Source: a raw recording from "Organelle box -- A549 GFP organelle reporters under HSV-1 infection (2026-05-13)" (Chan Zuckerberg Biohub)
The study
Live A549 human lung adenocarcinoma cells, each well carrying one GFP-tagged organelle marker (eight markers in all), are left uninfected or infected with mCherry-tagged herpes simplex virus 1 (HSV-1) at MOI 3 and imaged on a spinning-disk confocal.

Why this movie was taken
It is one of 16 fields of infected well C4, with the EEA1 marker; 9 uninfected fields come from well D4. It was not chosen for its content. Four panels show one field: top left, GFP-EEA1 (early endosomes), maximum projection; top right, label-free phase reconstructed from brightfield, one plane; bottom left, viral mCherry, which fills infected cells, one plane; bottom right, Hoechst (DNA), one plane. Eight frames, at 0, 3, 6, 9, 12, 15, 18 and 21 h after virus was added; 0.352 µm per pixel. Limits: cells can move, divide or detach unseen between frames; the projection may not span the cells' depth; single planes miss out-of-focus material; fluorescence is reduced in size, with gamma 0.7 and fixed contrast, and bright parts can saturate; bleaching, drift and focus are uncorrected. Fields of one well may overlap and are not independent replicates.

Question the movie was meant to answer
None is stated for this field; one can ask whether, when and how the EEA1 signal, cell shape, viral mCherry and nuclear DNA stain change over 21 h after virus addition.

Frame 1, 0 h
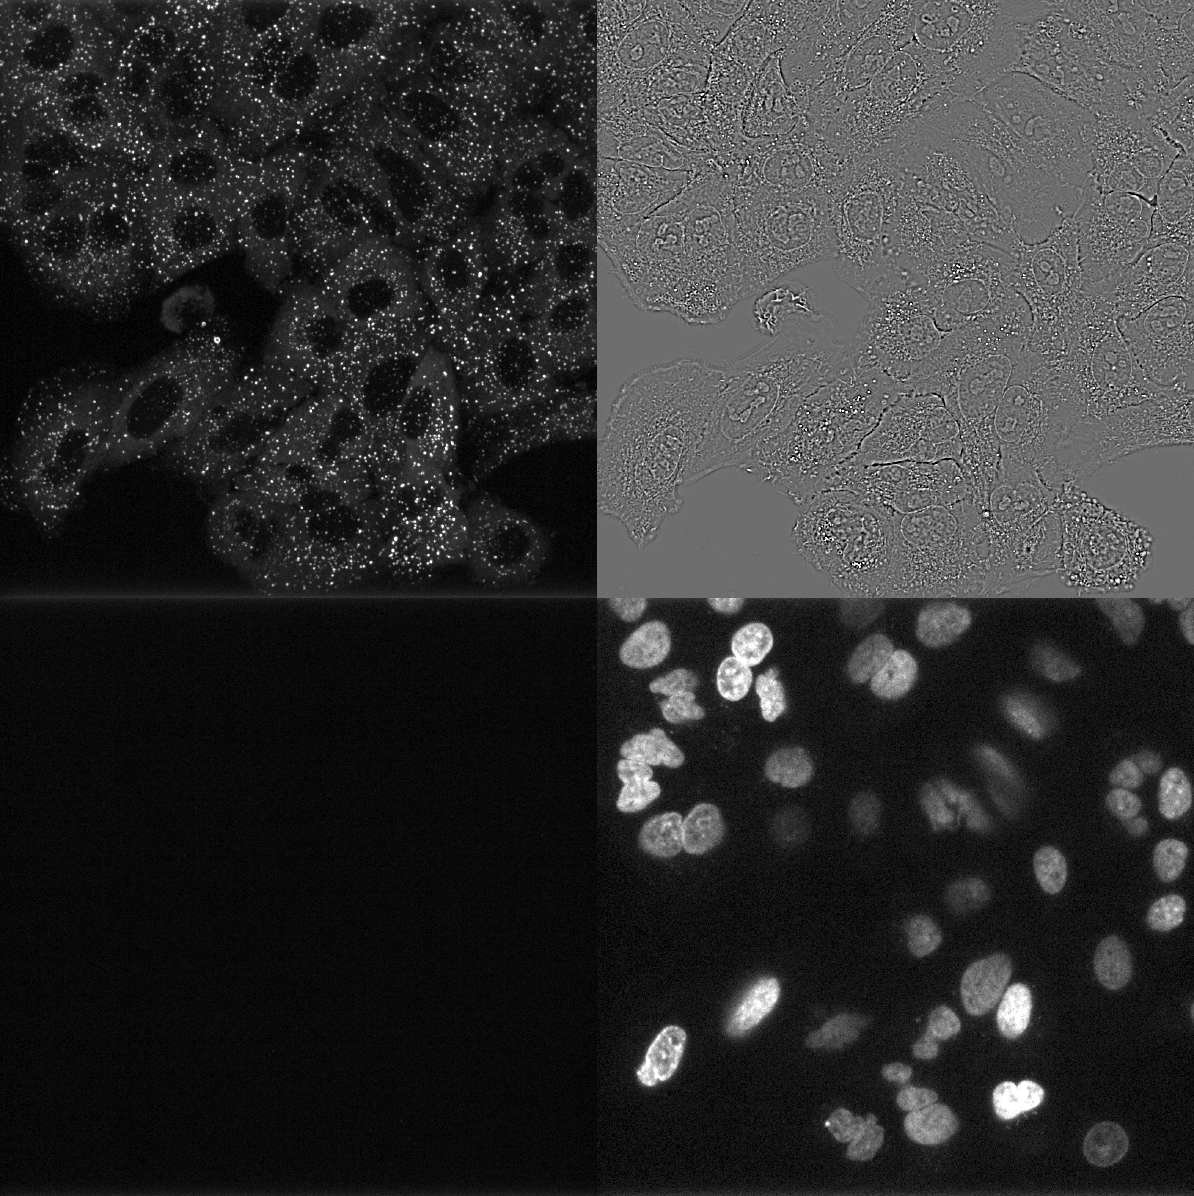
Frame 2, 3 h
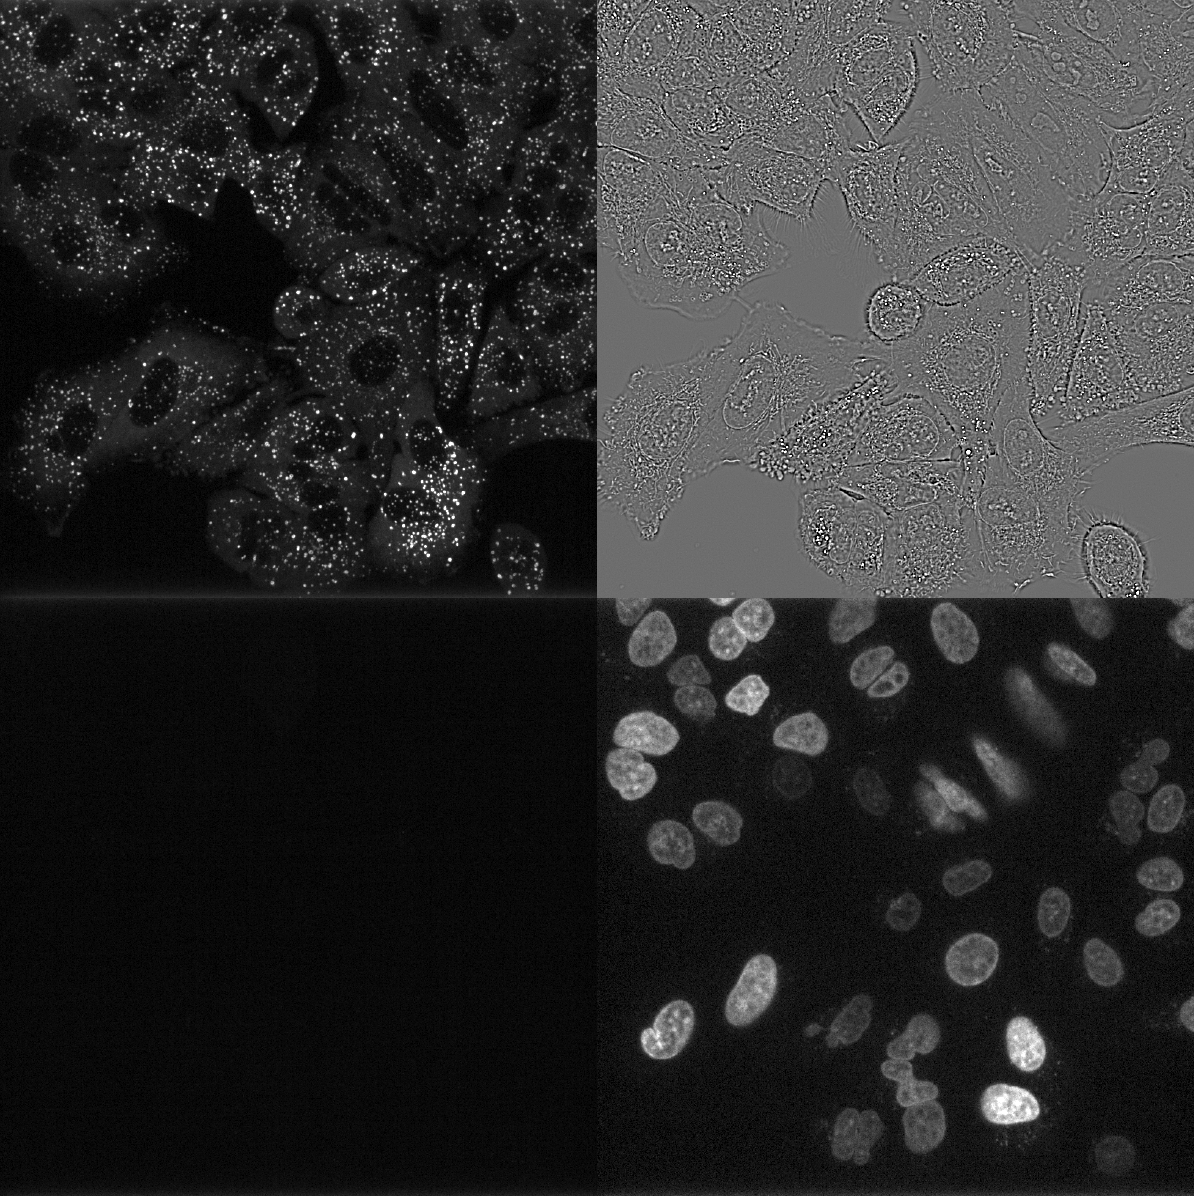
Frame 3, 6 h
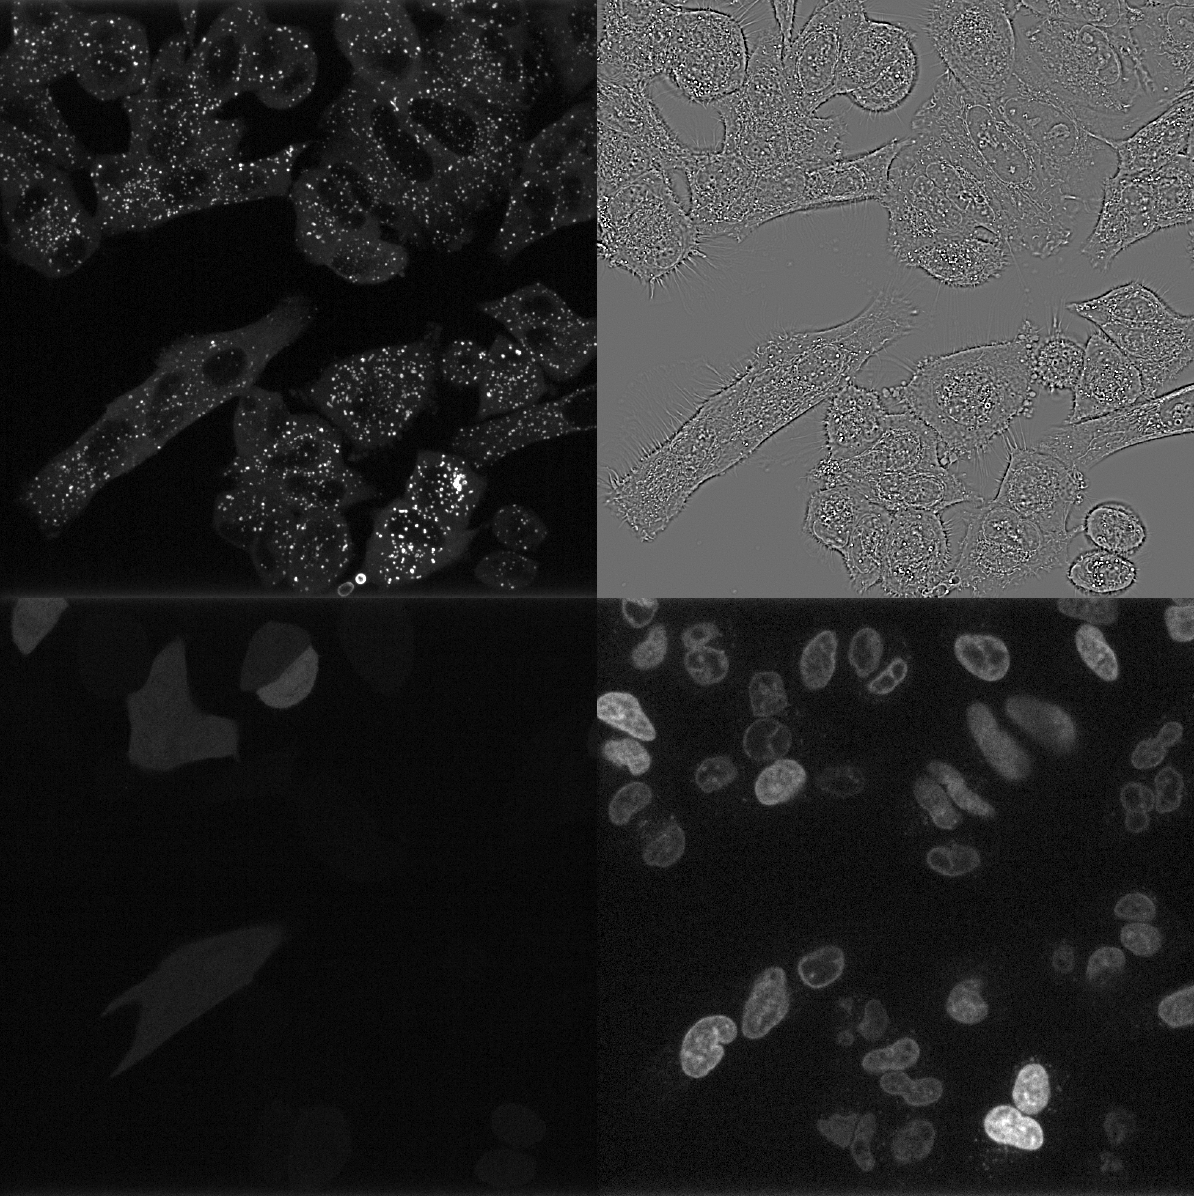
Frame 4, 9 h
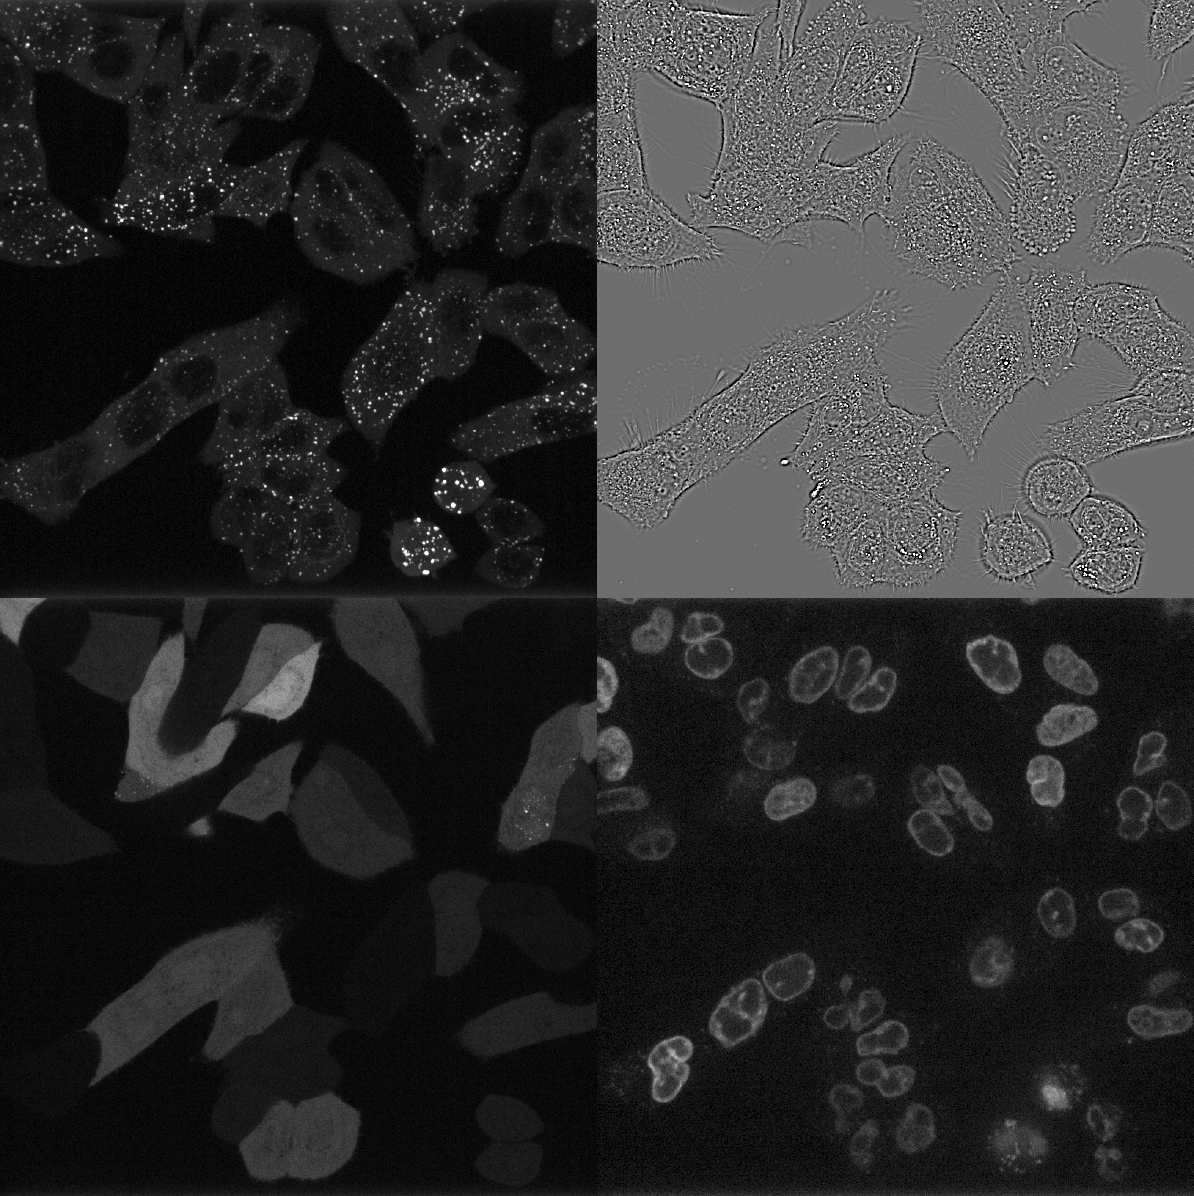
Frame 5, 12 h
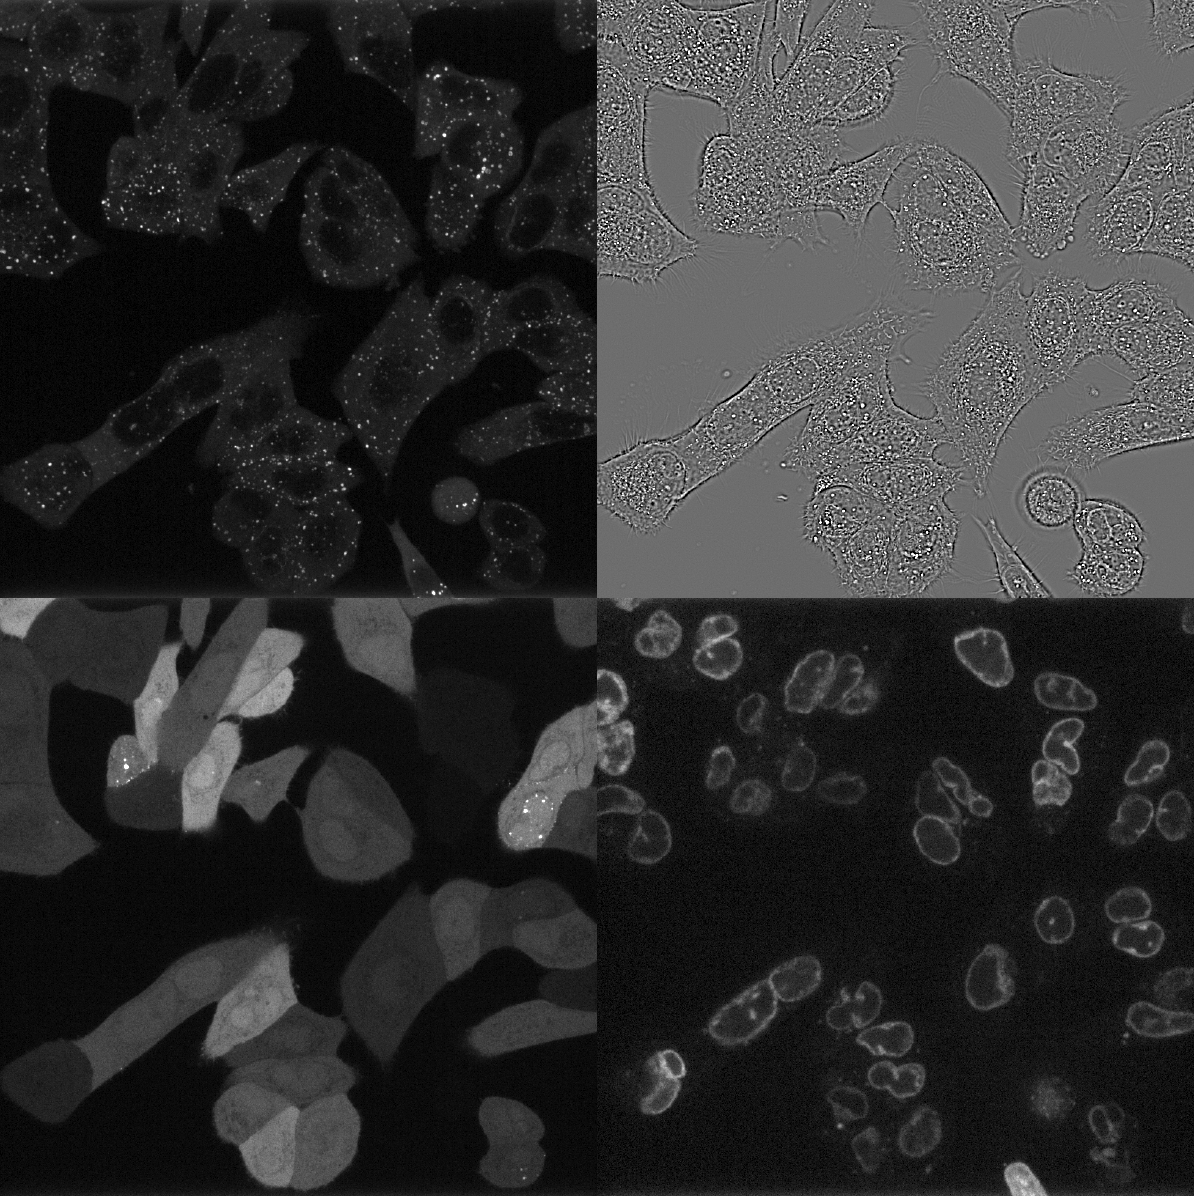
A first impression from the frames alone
The cell with the largest endosomes before infection lies where the least infected cells are later found. Seen: one cell already has larger, brighter EEA1 spots at 0 h. It and its neighbour stay mCherry-negative through 9 h. Afterwards a weakly positive round cell and a nearly negative spindle cell with large spots occupy this area, while almost every other cell is positive. Because the coarse endosomes preceded virus, the usual direction (virus changes endosomes) may be reversed: an endosomal state, or GFP-EEA1 overexpression, might trap virus or slow infection. Established: HSV-1 can enter some cell types by endocytosis. The spindle cell's identity is uncertain and only one or two cells are involved.

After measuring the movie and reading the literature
Coarse-endosome cells infected late, but by coincidence
Two neighbouring cells with unusually coarse early endosomes before infection turned on the virus's marker very late, but across four fields only 4 of 13 such cells were slow, against 15 of 75 others, so a general link is not supported.

Stated first: the decisive tests (all 16 fields, labelled capsids, sorting by GFP) could not be run, and the one test possible, in four fields of one well, came out against the claim.

Seen: in C_4_6 two adjoining cells have the coarsest early endosomes at 0 h, the only 2 of 50 nuclei at 1.7 times the median spot contrast or more. Both are at mCherry background at 9 h, as are about a quarter of cells. One becomes a round, weakly positive cell at 15 h. The other probably becomes the spindle cell, above background only at 21 h; since it enters at the frame border during an unseen 3 h, its identity is inferred.

If coarse endosomes slowed the virus, coarse cells elsewhere should light late. With cell A linked by hand, 0 h spot contrast does not predict mCherry at 12 h (n=88, rho -0.08, 95% -0.30 to 0.16). Of the coarsest, 4 of 13 are in the slowest fifth, against 15 of 75 others, and 2 of 11 without the index pair. The method does detect relations: mCherry at 9 h predicts 12 h (rho 0.83), and brighter mCherry goes with fewer EEA1 spots at 9-12 h. A round coarse cell in C_4_3 is positive at 9 h and bright at 12 h; so is a coarse area in C_4_1, though fusion there may blur identity.

Against my reading: one C_4_3 cell, coarse and Hoechst-bright, stays dark to about 15 h. C_4_3 alone shows a negative relation, while C_4_2 shows a positive one. Diffuse GFP has a weak negative link with mCherry at 12 h (rho -0.23, p=0.03 uncorrected) that is not seen from 6 h. In the most extreme 5%, 2 of 5 are slow, but these two are the index pair. A weak to moderate effect is not excluded.

Could image handling produce it? Coarseness at 0 h is in a maximum projection, which can stack spots in thick cells and inflate size, and some spots saturate; equally extreme cells in uninfected fields (1 of 40, 2 of 43) show that virus is not needed. The single mCherry plane may understate the round cell, but not the negative state at 6 h, when both were spread. The pair was picked after seeing the outcome.

No paper accompanies the data. Nearest is PMC10374626, where a five-marker set including EEA1 predicted HSV-1 poorly; PMC5671993 shows onset spreading over 3 h. What remains new is only a small null. Cause and mechanism are untested.

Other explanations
1. Coarse endosomes or GFP-EEA1 excess delay or trap virus (about 7%; mechanism untested). For: index pair, one C_4_3 cell, and a weak link of diffuse GFP with mCherry (0 to 12 h rho -0.23, p=0.03; 3 to 12 h -0.24, p=0.02; uncorrected). Against: that link is not seen at 0 to 9 h (-0.15, p=0.15) or 6 to 12 h (0.01); spot size shows nothing or the opposite sign (3 to 12 h spot area +0.21, p=0.03); 9 of 13 coarse cells are not slow.

2. A shared cell state (Hoechst-bright, perhaps polyploid, poorly effluxing or stressed) gives both traits (about 10%). For: both index cells and the C_4_3 cell are Hoechst-bright; Hoechst and spot contrast correlate at 0 h (rho 0.12 to 0.40); 6 h Hoechst predicts lower 12 h mCherry (rho -0.23, p=0.01), and 4 of 6 coarse, Hoechst-bright cells at 6 h are slow, but infected cells lose Hoechst by then, so both are confounded. Against: at 0 h, 3 of 17 Hoechst-bright cells against 15 of 70 others are slow.

3. Infection removes EEA1 spots, so late cells look coarse. Supported for 6-15 h; cannot explain coarseness at 0 h.

4. Rounding or focus: the round cell may be partly out of the single mCherry plane, which could weaken its signal. It does not explain the lack of signal at 6 h, when the cells were still spread with sharp nuclei.

5. The spindle cell is an immigrant: cannot be excluded.

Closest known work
Nearest: PMC10374626 (opened in passages). Fixed-cell multiplexed imaging of HSV-1 in single cells, mainly HeLa, some A549. Cell state predicts infection level, but five randomly chosen markers including EEA1 (with NRF2, p-ERK, CRT, GM130) had low predictive power. Agrees with the null here; differs in being measured after infection, and EEA1 alone is not reported in the passages read.

PMC5676043 (opened in passages): live HSV-1 infection of clones with 400 YFP-tagged proteins, levels at time zero against later viral expression. Geminin and RFX7 were the outliers; cell cycle, motility and density also predict. Same design; the passages read do not mention EEA1.

PMC5671993 (opened in passages): onset of HSV-1 mCherry differs by more than 3 h between cells and remains variable at high MOI. Explains late cells without endosomes.

PMC7848091 (opened in passages): review of HSV entry by fusion or low-pH endocytosis; no A549 statement in the returned passages.

PMC3673817 (abstract only): a ubiquitin-EEA1 chimera produces giant endosomes; no HSV.

Left as new: only a small live A549 null for EEA1 spot coarseness at 0 h against mCherry timing.

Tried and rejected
Spot fraction, spot area, spot contrast, diffuse GFP, Hoechst and nuclear area at 0, 3 and 6 h against mCherry at 9, 12 and 15 h, linking limits 25 and 40 px. Single-field signs conflict: C_4_3 negative for 0 to 12 h spot fraction, C_4_2 positive (6 to 12 h +0.50, p=0.003), main and C_4_1 mostly not significant, with C_4_1 spot area negative at 6 to 12 h (-0.39, p=0.04) and main positive at 3 to 12 h (+0.40, p=0.04). Slow cells traced back had low as well as high early spot ranks. A coarse-plus-high-GFP count in a check used the wrong column and is discarded.

Not run: regression over all 16 fields, tracking of incoming capsids, sorting by GFP level, finer-interval tracking of the spindle; the data here do not allow them.

Limits: tracking over 3 h steps loses about half the cells, and fast movers most; links were checked by eye only for the named cells. Spots are read in a radius around nuclei, not in cell outlines. Fields share one well and may overlap. "Not real" refers to the claimed relation; the two cells themselves are real.

